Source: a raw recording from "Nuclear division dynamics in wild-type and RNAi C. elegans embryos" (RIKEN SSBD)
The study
A collection of 3D time-lapse recordings of early C. elegans embryos, either wild type or with one gene silenced by RNAi, made to measure nuclear division dynamics.

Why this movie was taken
It is one of the untreated wild-type recordings in the collection, not selected for any particular event. Imaging is label-free DIC: there is no fluorescent marker, and contrast comes from differences in optical path, with a shadowed look. The six panels are six focal planes of the same embryo, 3.5 µm apart, in reading order, so a nucleus can pass from one panel to the next, and planes away from the focus of a structure show it blurred or not at all. No projection is used. Scale 0.158 µm per pixel. There are 180 frames, 40 s apart, from 0 to 119.3 min; time since fertilisation is not recorded and anterior is not marked. Each frame was shrunk and divided by its median brightness, so overall brightness changes over time cannot be read. 25 frames are missing and appear black; these are gaps in this copy.

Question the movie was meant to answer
When and where do nuclei divide in an unperturbed early embryo, and how do their number and positions change over time?

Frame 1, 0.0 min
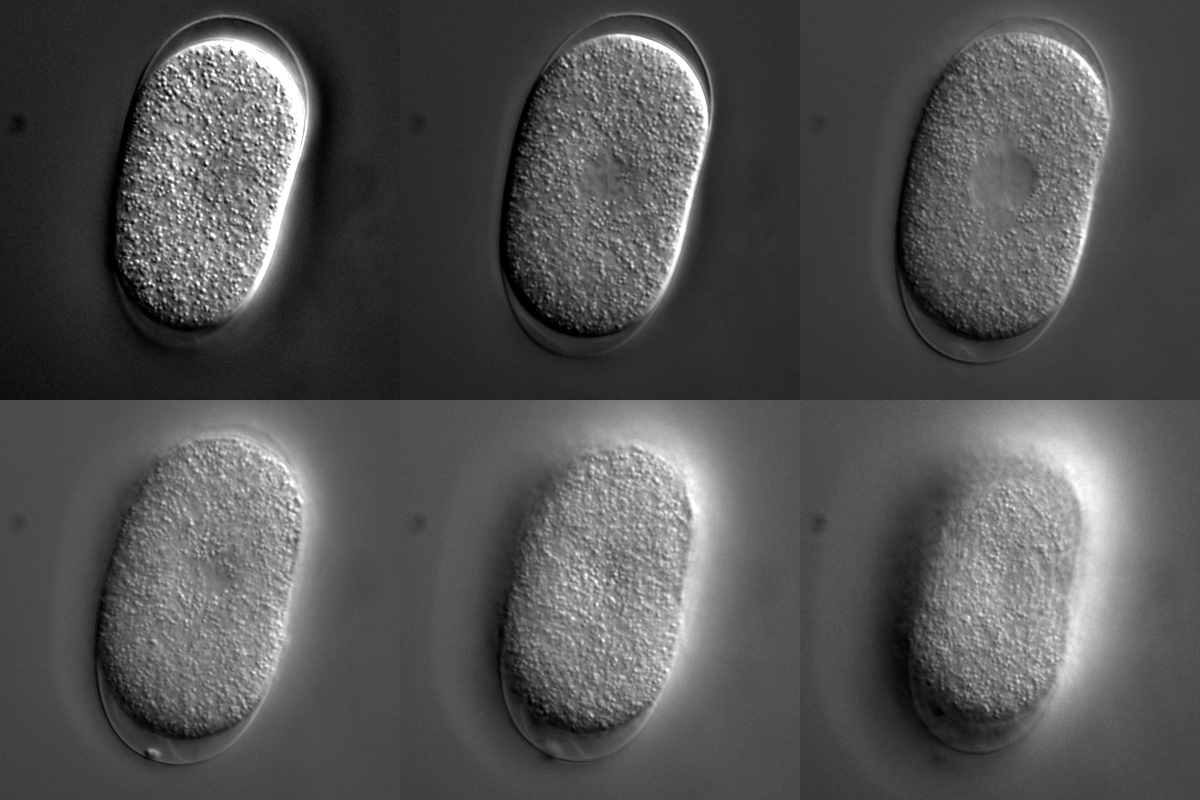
This is a *C. elegans* zygote, a single large cell inside its eggshell, packed with yolk granules and other organelles that give DIC its rough texture. Nuclei and spindles exclude these granules, so they appear as smooth areas. In wild-type embryos, the egg and sperm pronuclei meet near the posterior, then microtubules from the sperm-derived centrosomes pull them to the centre and rotate them onto the long axis. PAR polarity then biases cortical pulling on the spindle, giving a larger anterior AB cell and a smaller posterior P1, whose descendants divide on different schedules. The recording follows where and when these nuclei divide without any gene silenced.

At the start, the embryo is still one cell, with no furrow or internal boundary in any plane. One round, granule-free nuclear region lies near mid-length, sharp in the third plane and blurred in its neighbours. A faint line across it suggests two pronuclei pressed together, so the zygote is probably at or just after pronuclear centration, shortly before its first mitosis. The smooth outline still visible argues that the nuclear envelopes have not fully broken down. A small body beneath the shell at one end may be a polar body, which would hint at anterior, but unequal division will be better evidence.

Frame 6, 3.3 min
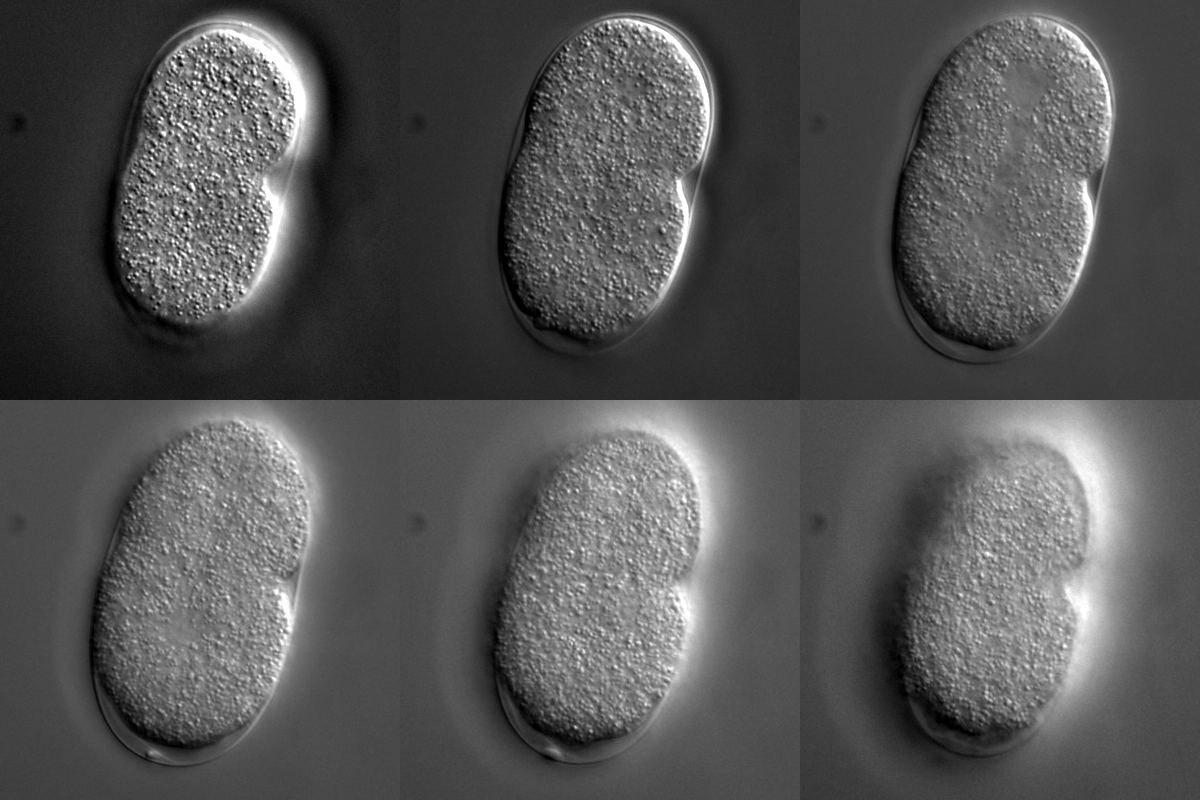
The zygote has gone through its first mitosis and begun cytokinesis. The nuclear outline is lost by 0.7 min, so the envelopes broke down almost at once, supporting the late-pronuclear reading. By 2.0 min the granule-free region stretches along the long axis, as a spindle does when its microtubules exclude yolk. By 3.3 min separate clear areas, probably spindle poles, lie in each half, implying anaphase is under way, though chromosomes are not resolved.

The furrow is faint at most at 2.7 min, then cuts in quickly, much deeper on one side. In other *C. elegans* zygotes, anillin and septins make the actomyosin ring close unevenly like this. The cell also lengthens to fill more of the shell.

The furrow crosses the axis nearer the end opposite the possible polar body, and one clear area sits close to that end. Stronger posterior cortical pulling would explain this, making that end the likely posterior, the future P1.

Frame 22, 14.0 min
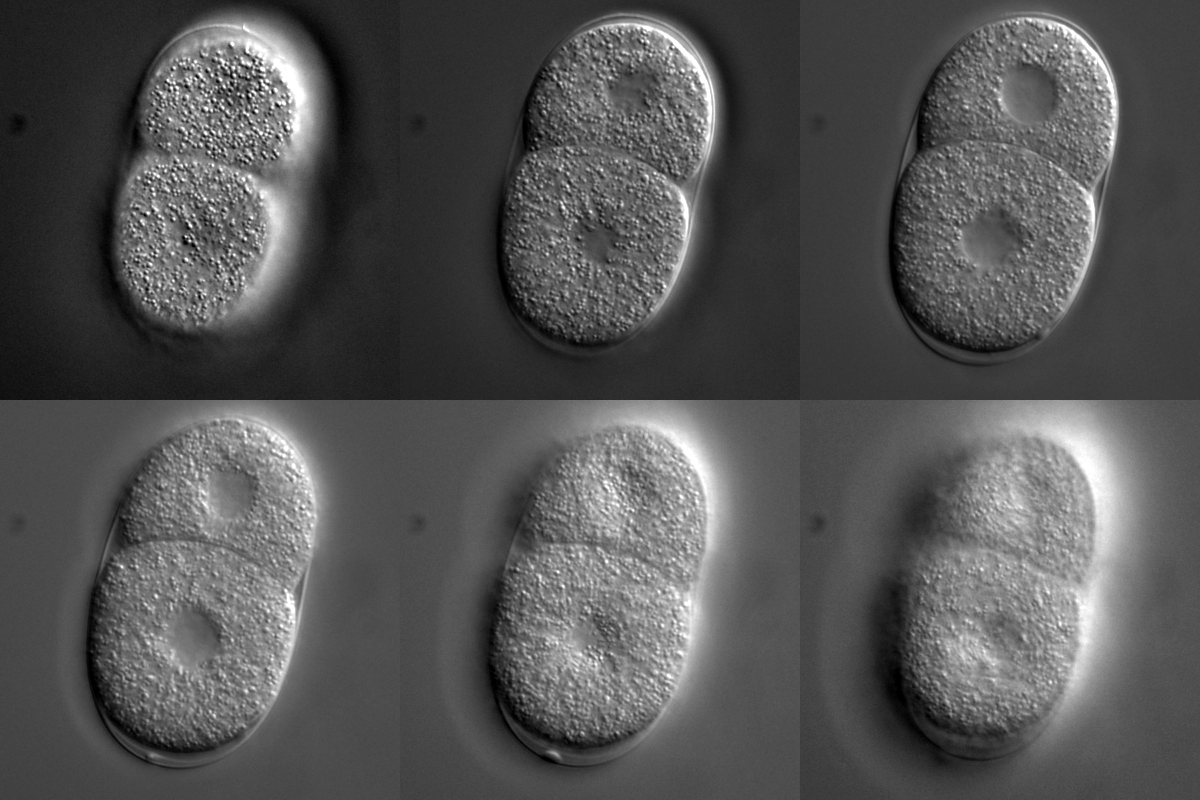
The embryo has completed its first cleavage, and both daughters have rebuilt nuclei and passed through most of an interphase without dividing again. The furrow has separated the cells by 5.3 min. The larger cell, opposite the likely posterior end, is away from the pole I had been reading as posterior. That makes it AB and the smaller cell P1, supporting the earlier axis call.

Small, smooth nuclei are back by 5.3 min as envelopes reassemble, then swell through 14.0 min, probably by importing proteins while replicating DNA. The AB nucleus first forms close to the new boundary, with a clear zone on its far side that is probably the centrosome region. It reaches mid-cell by about 8.7 min, a rapid shift best explained by microtubules and dynein centring the nucleus with its centrosomes.

The boundary starts nearly flat, then bows into P1 by 12.0 min as AB rounds up. Higher AB cortical tension or pressure could cause this, but DIC cannot measure either. At 14.0 min the AB nucleus has a slightly less even outline than P1's, perhaps nearing mitosis. In wild-type embryos AB divides first, but both nuclei are still intact here.

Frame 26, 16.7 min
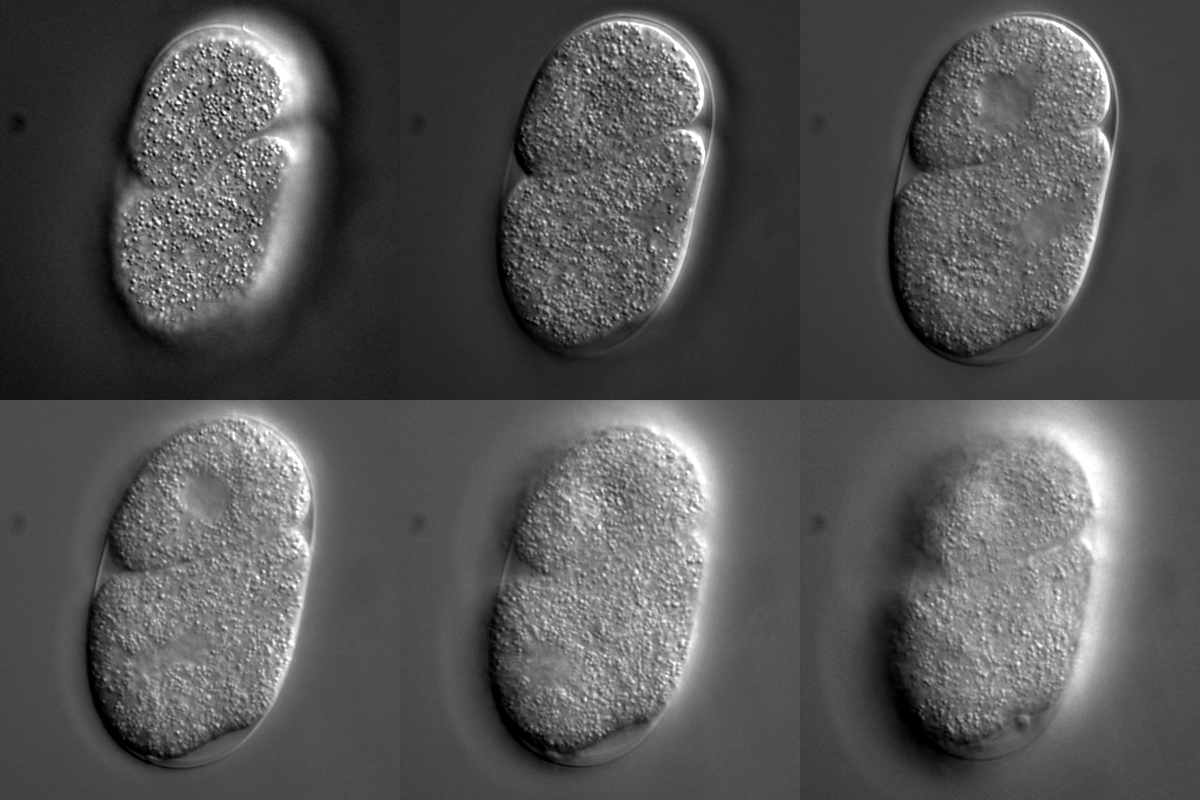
AB has entered mitosis ahead of P1 and has reached anaphase or later, confirming the earlier hint from its uneven nucleus. AB's nucleus becomes smaller and ragged through 15.3 min, consistent with envelope breakdown and spindle assembly. By 16.7 min, two granule-free areas lie far apart on opposite sides of AB and in different focal planes, so the spindle is oblique in depth as well as across the cell. They are probably spindle poles with separating chromosomes, although DIC does not resolve these.

AB also stretches obliquely, tilting its boundary with P1, while its anterior cortex flattens and indents, probably marking early furrowing. In wild-type embryos the AB spindle skews as the cell divides, placing one daughter (ABp) more posteriorly. Confinement of the elongating spindle by the shell was one proposed cause; other work instead supports chiral, counter-rotating cortical flows that turn the cell against its surroundings [PMC7394549]. DIC shows neither force. The clear area nearer P1 probably marks future ABp.

P1's nucleus remains intact and shifts toward mid-cell, perhaps during centrosome repositioning; its delay fits the known slower P1 cycle.

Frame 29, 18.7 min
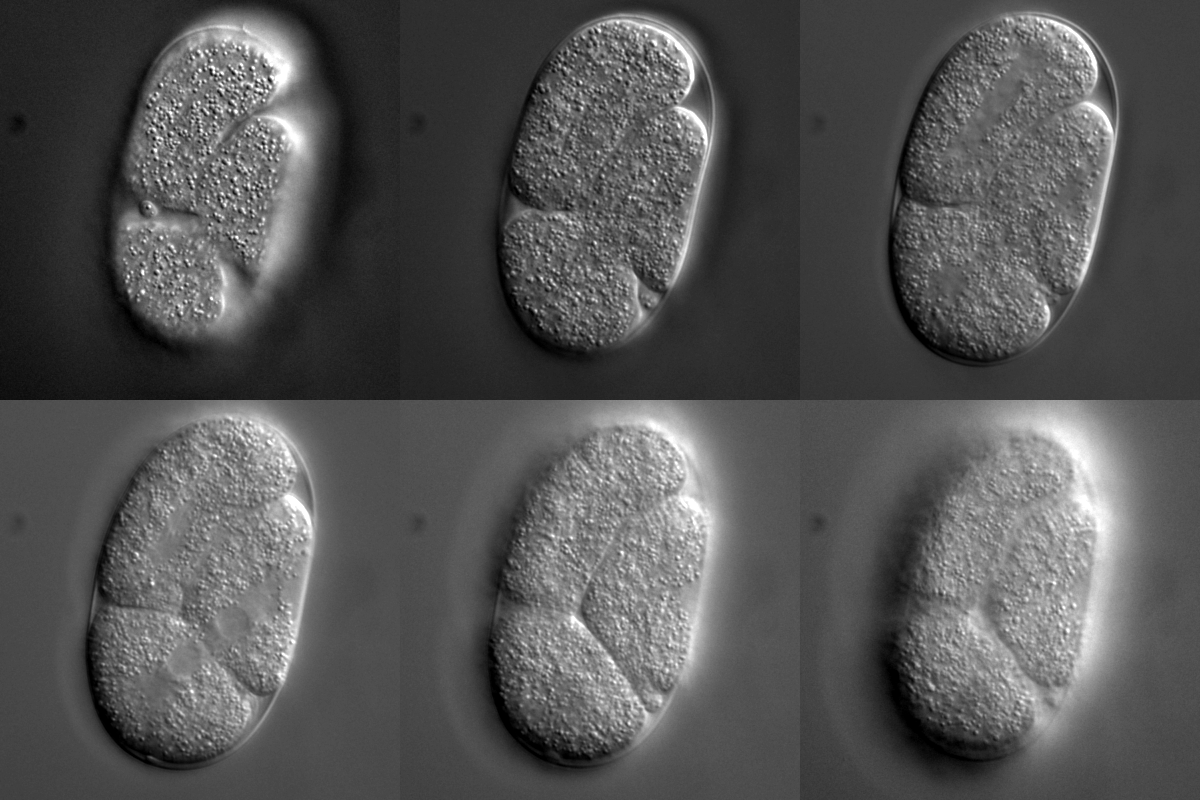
AB completes most or all of its cleavage, making a three-cell embryo, while P1 follows it into mitosis. The furrow deepens from AB's anterior cortex between 17.3 and 18.0 min, and by 18.7 min a boundary separates ABa from ABp in several planes. A small round nucleus has reformed in each daughter, right beside the new boundary, the same starting position AB's nucleus took after first cleavage. The clear areas seen far apart at 16.7 min were therefore probably mostly centrosome regions.

ABp now wedges alongside P1, supporting the earlier fate call. Its side is, from known wild-type development, the future dorsal side.

P1's nucleus turns ragged by 17.3 min and is lost by 18.0 min, roughly 2–3 min after AB's. A long clear zone then runs obliquely along P1 as the cell elongates, marking a spindle; DIC cannot say whether anaphase has begun. This orientation fits the known rotation of P1's centrosomes toward the anterior–posterior axis.

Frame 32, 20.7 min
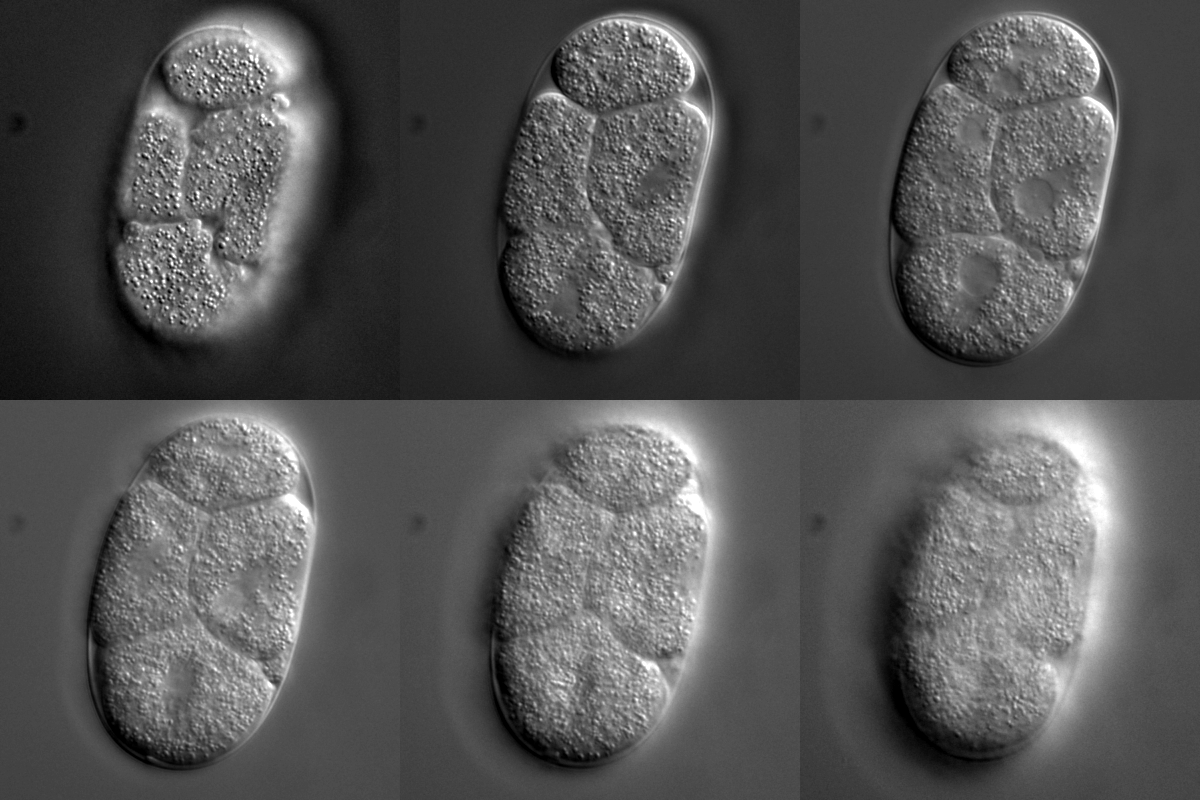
P1 has divided, giving a four-cell embryo of ABa, ABp, EMS and P2 in the usual diamond. At 19.3 min P1's partition shows only in the deep planes; by 20.0 min it cuts the cell in most planes, so most of the ingression took about a minute. P1's finished partition follows AB's by little more than a minute, although its envelope broke down 2–3 min later, so P1 spent no longer in mitosis than AB; its delay arose before mitosis. The posterior daughter, P2, is smaller than EMS. This fits a second unequal division along the anterior–posterior axis, and makes anaphase the likely reading of the 18.7 min spindle. EMS's small nucleus has reformed near the new boundary.

The ABa and ABp nuclei, further along, have enlarged and left their shared boundary, repeating the centring seen in AB.

ABp now bulges into EMS, whose side is by known fate ventral. P2 touches both cells but not ABa. In wild-type embryos, these contacts let P2 signal to ABp through Notch and to EMS through Wnt; DIC shows only the contacts.

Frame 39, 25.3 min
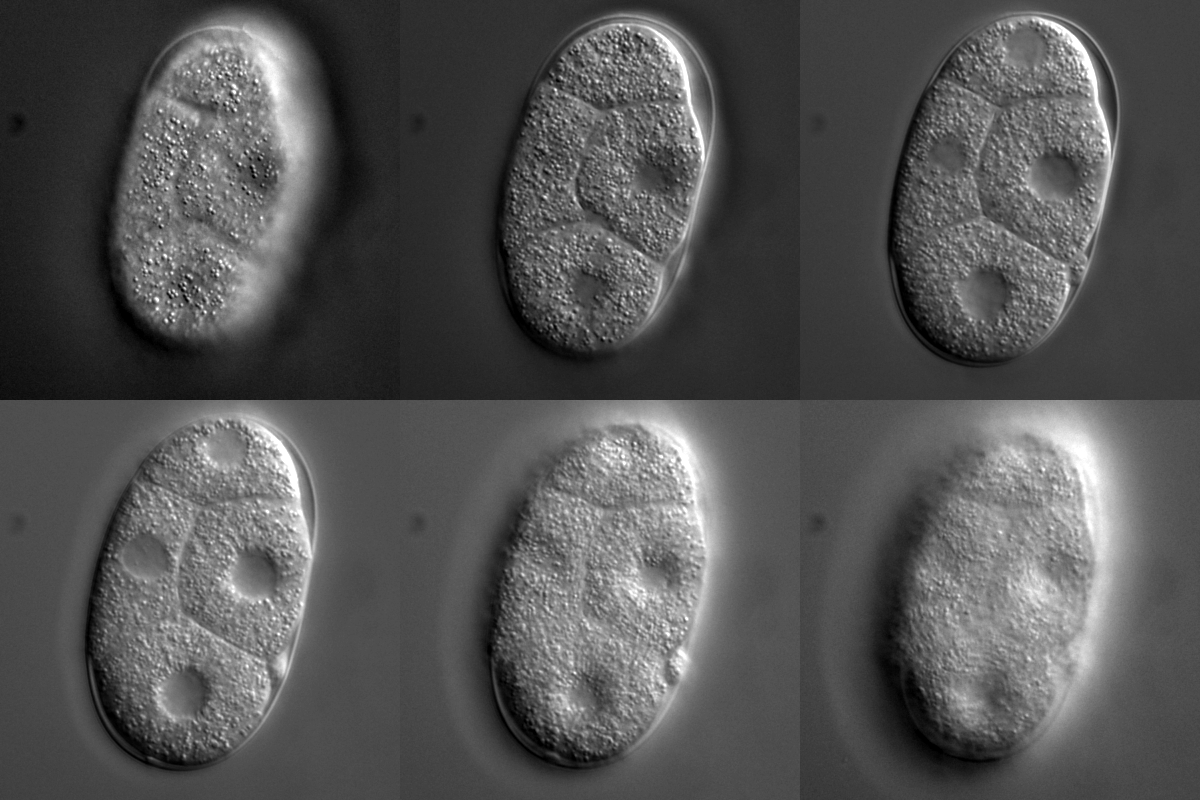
All four cells are in interphase. None divides, and the two sisters born last, EMS and P2, catch up by rebuilding their nuclei. EMS's nucleus leaves the P2 boundary and moves about 3–4 µm to mid-cell by about 24.7 min, the same centring seen in AB and its daughters but slower. P2's nucleus is already small and round beside the EMS boundary at 20.7–21.3 min, with a flat clear band on its far side that is perhaps the centrosome region, since other embryos flatten the posterior centrosome into a disc late in division. P2's nucleus does not stop at mid-cell: it crosses about 5 µm of cytoplasm and by 25.3 min lies off-centre, toward the posterior cortex.

The ABa and ABp nuclei, with their head start, are rounder and larger, and still well outlined at 25.3 min, so neither shows clear signs of mitotic entry.

The cells also pack together: P2 loses its rounded shape, clefts between the cells close and contacts broaden. Falling cortical tension after mitosis, with cadherin adhesion, probably drives this. The longer contacts would give P2 more membrane for signalling to ABp and EMS.

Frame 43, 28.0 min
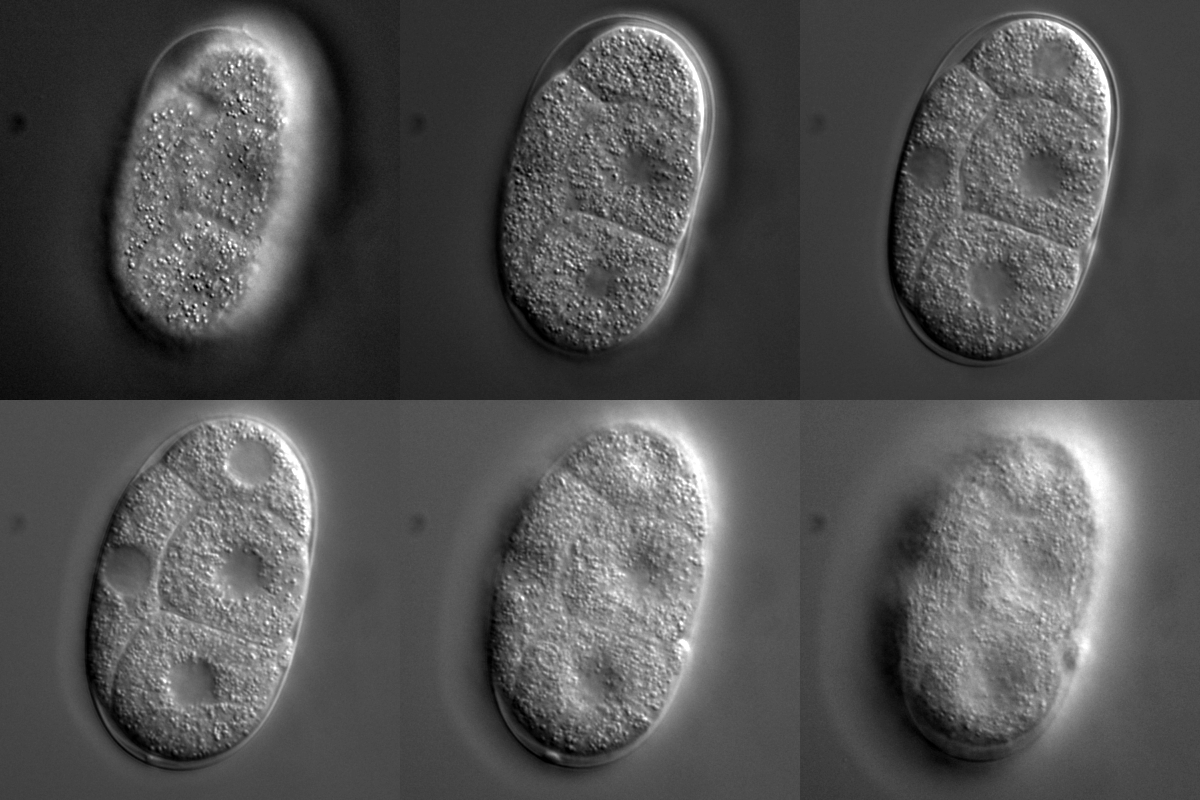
ABa and ABp are entering their next mitosis almost together, while EMS and P2 remain in interphase with smooth, round nuclei. The ABa and ABp nuclei are still well outlined at 26.7 min, but by 28.0 min granules encroach on their ragged edges. This fits late prophase or envelope breakdown, though chromosomes and spindles are not resolved. It comes about 9–10 min after their birth, and it renews the AB lead over the P1 lineage.

The four cells also rearrange without dividing. EMS lengthens along the ventral side, wedging toward P2 and sending a thin flank alongside ABa by 28.0 min, and its nucleus moves toward the ventral cortex. P2 shifts dorsally with its nucleus, closing the gap beneath the dorsal shell and opening one ventrally. The ABa–ABp boundary loses much of its tilt. Mitotic rounding of the AB daughters inside the tight shell could squeeze the softer EMS outward; active EMS spreading is an alternative.

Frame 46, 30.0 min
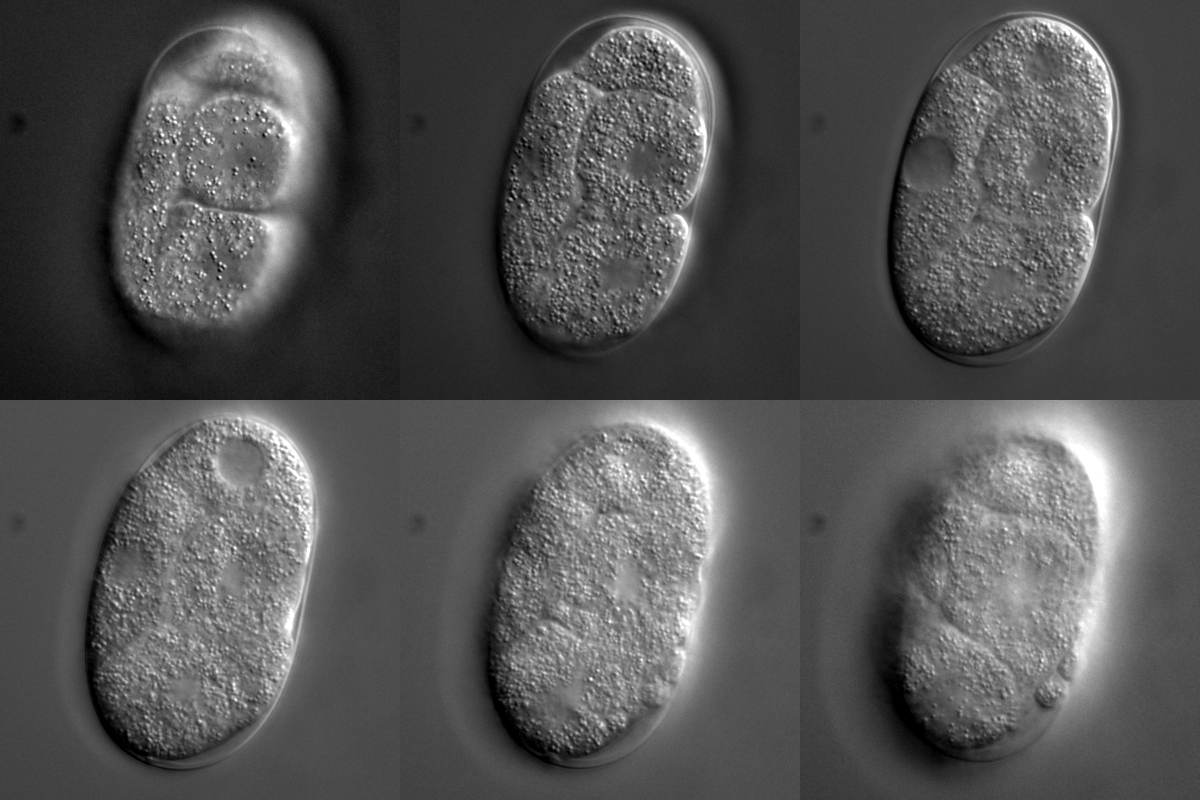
ABa and ABp have moved from ragged-edged prophase to separated spindle poles within 2 min, while EMS and P2 stay in interphase with intact, round nuclei. At 28.7 min each AB daughter still holds one ragged central clearing. By 30.0 min each has separate clear areas in shallow and deep planes and only diffuse ones between. Both spindles therefore run mostly through the depth of the embryo, the left–right axis, and are probably in anaphase. DIC does not resolve the chromosomes, and furrows lying nearly parallel to the focal planes would be hard to see.

The cells also bulge toward both flanks, where a sharp cleft now separates ABa from ABp, as expected when spindles elongate in depth. ABa's deeper clear area lies more anterior and ventral than its shallow one. In wild-type embryos, chiral cortical flows tilt these spindles, placing left daughters anterior. The tilt here fits that, but the stack's direction is not given, so handedness stays unproven.

